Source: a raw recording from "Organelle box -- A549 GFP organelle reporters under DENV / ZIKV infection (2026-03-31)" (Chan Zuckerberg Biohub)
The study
Live A549 human lung adenocarcinoma cells, each well carrying one GFP-tagged organelle marker, were imaged in 3D every 6 h on a spinning-disk confocal, uninfected or with dengue or Zika virus. The collection surveys several organelles over time. For this marker the record lists 9 dengue fields (well C4) and 17 uninfected fields (wells A4, B4).

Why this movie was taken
It is one dengue field from well C4, not chosen for what it shows. Left: GFP-tagged PEX3, marking peroxisomes, as a maximum projection that may not span the cells' whole depth (gamma 0.7, reduced in size; the brightest parts can saturate). Right: label-free phase of the same field, one plane, reconstructed from brightfield. Only 4 frames, 0, 6, 12 and 18 h after the first; filming began a few hours after virus was added, exact delay and dose not given. 0.352 µm per pixel. No channel reports which cells are infected. Cells can move, divide or detach unseen between frames. Bleaching, drift and focus are not corrected. Fields of one well may overlap and are not independent replicates.

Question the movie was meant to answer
In a well given dengue virus, do the number, brightness or distribution of PEX3-labelled peroxisomes, or the cells' shape and number, change over 18 h, and does any change differ from uninfected wells?

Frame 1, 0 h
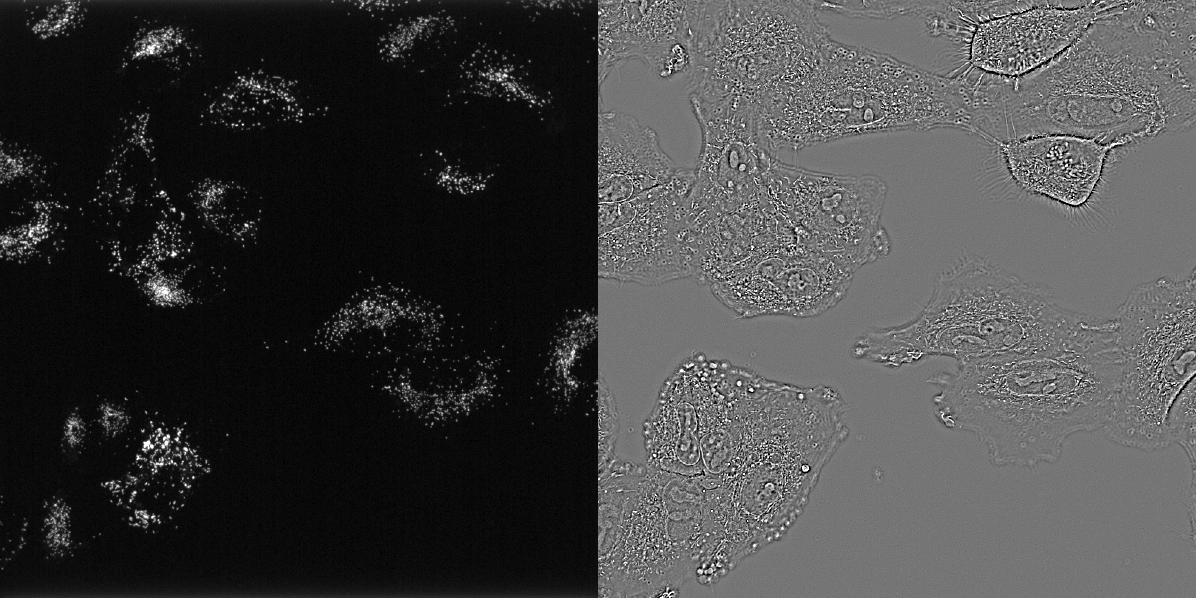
These A549 lung carcinoma cells carry their peroxisomes as many separate small organelles, marked here by GFP-PEX3; close to a hundred puncta per cell can be resolved, certainly an undercount where they overlap. PEX3 sits in the peroxisomal membrane and docks PEX19, the chaperone that delivers new membrane proteins, so the organelle depends on it for assembly. Peroxisomes shorten very-long-chain fatty acids, start ether-lipid synthesis, break down hydrogen peroxide and host some of the antiviral adaptor MAVS. Dengue replicates on remodelled ER. In other work flavivirus capsid binds PEX19 and peroxisome numbers fall, although Zika capsid that cannot bind PEX19 still lowered them in A549 cells [PMC8874546]; the experiment can test for such a loss.

At this point, a few hours after virus was added, the population looks largely intact. Most cells are flat and spread in loose islands, with clear nuclei and nucleoli, and their peroxisomes form caps or crescents beside the nucleus that thin toward the margins, as expected if microtubules hold them near the cell centre. Cells already differ: one in the lower-left island has larger, brighter puncta, perhaps from clustering or higher marker expression, while neighbours have fine, dim ones. Two compact cells trail retraction fibres, so they have pulled in their edges, through migration, approaching or recent division, or stress. None of this identifies infected cells, and this frame is not a pre-infection baseline.

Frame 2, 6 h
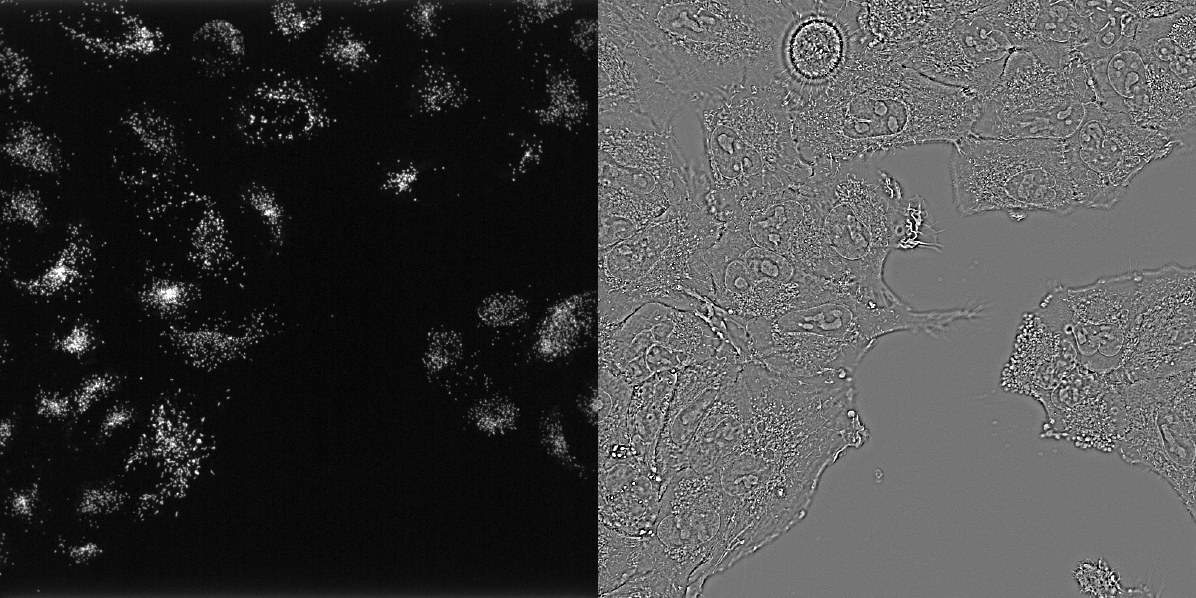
The population stays motile and viable, with no evident collapse of its peroxisomes. The upper and lower left islands have spread and met into a nearly continuous sheet, while the central pair is gone from its old position, probably having joined the cells to its right. The field now holds many more cells: PEX3-positive groups nearly double and cell cover rises from about 62 to 75%. Division may contribute, but so large a gain in 6 h probably also needs cells moving in; a speck in the cell-free gap has kept its place, so the field has not shifted.

The two compact cells with retraction fibres are no longer there. Flat cells with PEX3 clusters occupy their places, so they have probably re-spread rather than died. One cell near the top has rounded up with a smooth outline, and its peroxisomes are dim and gathered mostly on one side. This fits mitosis, when peroxisomes in some other human lines collect around the spindle poles [PMC2633614], though early detachment remains possible.

Elsewhere PEX3 still marks abundant separate puncta. Several cells in the crowded left sheet gather them into a compact juxtanuclear cluster, perhaps because they have less room to spread. What looks like the same coarse-punctate lower-left cell keeps its large puncta, favouring a lasting cell-specific difference. None of this can yet be assigned to dengue.

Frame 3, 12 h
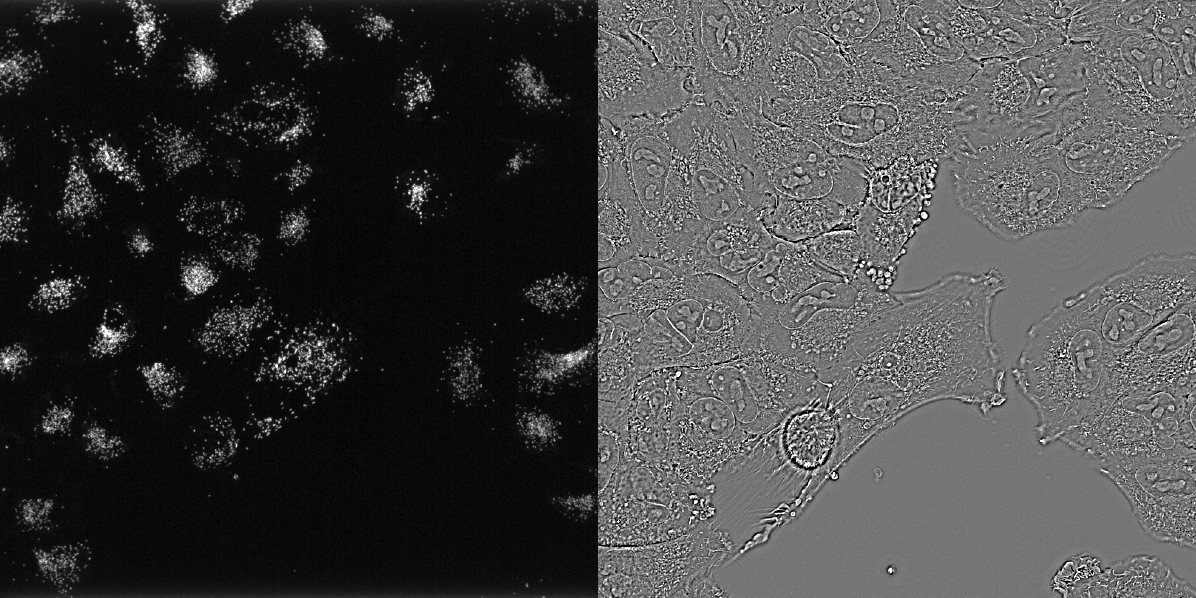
The cells keep migrating and probably dividing, with their peroxisome population apparently intact. The left sheet has packed in more cells and pushed into the gap, led by a broad, flat lamella. The cell behind that lamella has coarse, bright, partly elongated PEX3 structures and may be the coarse-punctate cell followed earlier, now at the free edge after moving roughly 60 µm. If so, the trait persists through movement, and elongation could reflect peroxisome growth before fission, but need not be viral.

The rounded cell near the top is gone and spread cells occupy its area, which favours mitosis over death, though its daughters cannot be traced. Another cell has rounded at the lower margin, with fibres around its base and sparse peroxisomes lying mainly on one side, again suggesting mitosis. Its fibres span the ground the coarse-punctate cell covered 6 h ago, so that cell could instead be this rounded one, and its identity is uncertain. A blebbed cell at the sheet's edge may be retracting or stressed.

Most other cells keep many separate puncta, compact in crowded areas. No general loss is evident, but without infection status this does not exclude an effect of dengue.

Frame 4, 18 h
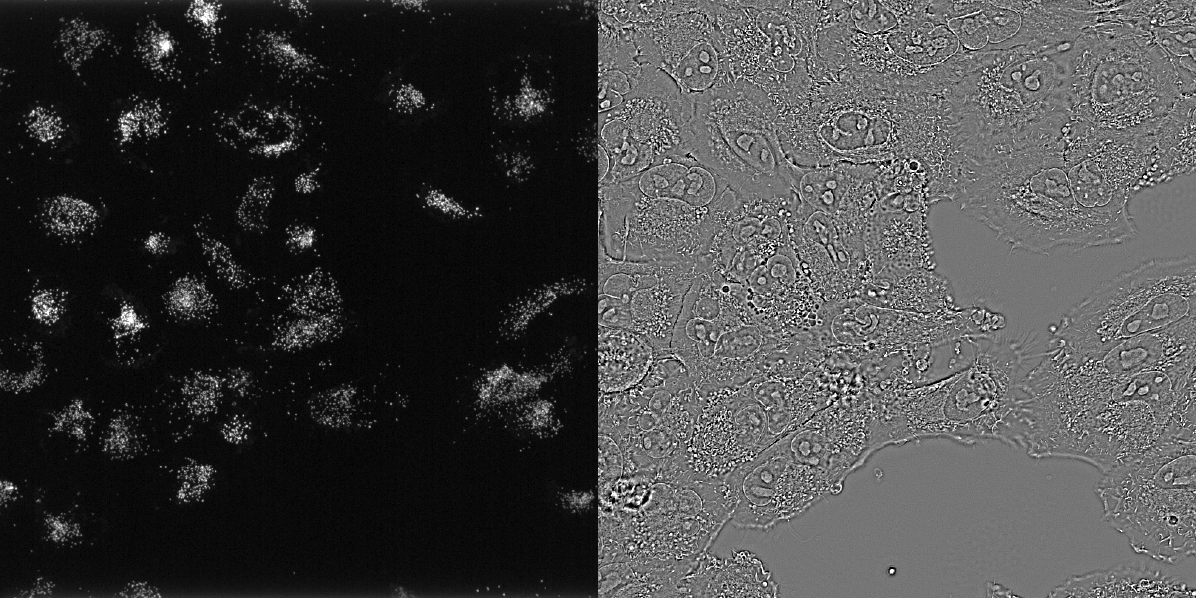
The separate cell groups are now joining while most cells keep abundant peroxisomes. The left sheet has reached the right-hand island through a spread cell with fine protrusions, narrowing the gap. The broad lamella has given way to a tapered process, probably because its cell retracted or turned.

The rounded cell at the lower margin is gone; two nuclei lie close together in flat cytoplasm near its site, consistent with completed division, though parentage is unproven. The blebbed edge cell's region is now flatter, with small PEX3 clusters still present, so its blebbing probably was not terminal. At the far left a large, smooth rounded cell, probably entering mitosis, keeps a crescent of peroxisomes. A separate dense, refractile body below it carries almost no PEX3 signal, which favours a dying cell or debris.

Some cells in the left sheet have become coarsely granular or filled with small round droplets or vacuoles, yet still carry peroxisomes. Stress, stored lipid, uptake of debris or infection could each produce this.

The coarse, elongated PEX3 structures are no longer recognisable: the former lamella area now holds finer puncta. This weakens the reading of a lasting trait; fission, division or cell replacement could explain it. Compact and perinuclear patterns persist elsewhere. No general peroxisome loss is visible, but attribution to dengue still requires infection status.

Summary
PEX3 sits in the peroxisomal membrane and docks PEX19, which delivers new membrane proteins, so its GFP signal shows where these lipid-oxidising, peroxide-breaking organelles are. Microtubule motors move peroxisomes in mammalian cells [PMC5888202] and probably hold many near the nucleus. At 0 h, loosely spread cells carry peroxisomes as separate puncta in juxtanuclear caps. By 6 h the left islands have formed a sheet and PEX3-positive groups have nearly doubled; the field did not shift, so immigration plus division is likely. Two compact cells re-spread by 6 h. Cells rounded at 6 and 12 h, with sparse peroxisomes mainly on one side, are gone a frame later, leaving spread cells there, which suggests mitosis. A broad lamella at 12 h narrows by 18 h, when the left sheet meets the right-hand island and some of its cells look granular or vacuolated. Most cells keep abundant peroxisomes.

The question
The movie and its comparisons answer this partly. From 0 to 18 h PEX3-positive groups about double (16 to 32), mostly by 6 h, and cell cover rises from 62 to 86%. Two other dengue fields (17 to 37, 24 to 39) and three uninfected ones (19 to 38, 21 to 41, 22 to 41) gain similarly. Median punctum brightness changes little in this field (27 to 24) or in controls (within about 6%), so no general dimming is seen. Resolved puncta per cell-covered area hold steady in the three dengue fields and rise by 0–18% in the controls, with overlapping values: no peroxisome loss is evident, but a modest deficit is possible. Median group radius contracts here (8.2 to 6.7 µm) and in every other field, to 6.8 µm in the other dengue fields and 6.8–7.3 µm in controls, so compaction is not dengue-specific. Coarsely granular phase texture rises in all three dengue fields, to 5–8% of cell area, and falls in all three controls, to 2–5%; focus or well differences could cause this. With one dengue well, unmarked infected cells and uncorrected bleaching, depth and focus, no effect can be assigned to virus.

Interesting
1. Peroxisome groups contract as cells crowd, mainly by 6 h here, and also without virus. Smaller cell area may pull organelles toward the microtubule-organising centre; crowding is a sufficient explanation so far. Test: relate cluster radius to cell area in both conditions, with viral-antigen staining and nocodazole.

2. The cell with coarse, partly elongated puncta is recognisable at 0 and 6 h and possibly at 12 h, though it may instead be the cell that rounds up at the margin then. At 18 h only finer puncta occupy the area. Fission after growth, division or cell replacement could explain this. Confidence is low at this interval. Test: image every few minutes with a nuclear marker, with and without DRP1 knockdown.

3. Granular, vacuolated or refractile cells appear in the dengue well by 18 h, most clearly here and in one other dengue field, though a control field also holds refractile cells. Infection, lipid storage or ordinary death could be responsible; confidence is low. Test: stain for dengue NS3, lipid droplets and active caspase-3 in more wells, with focus matched.

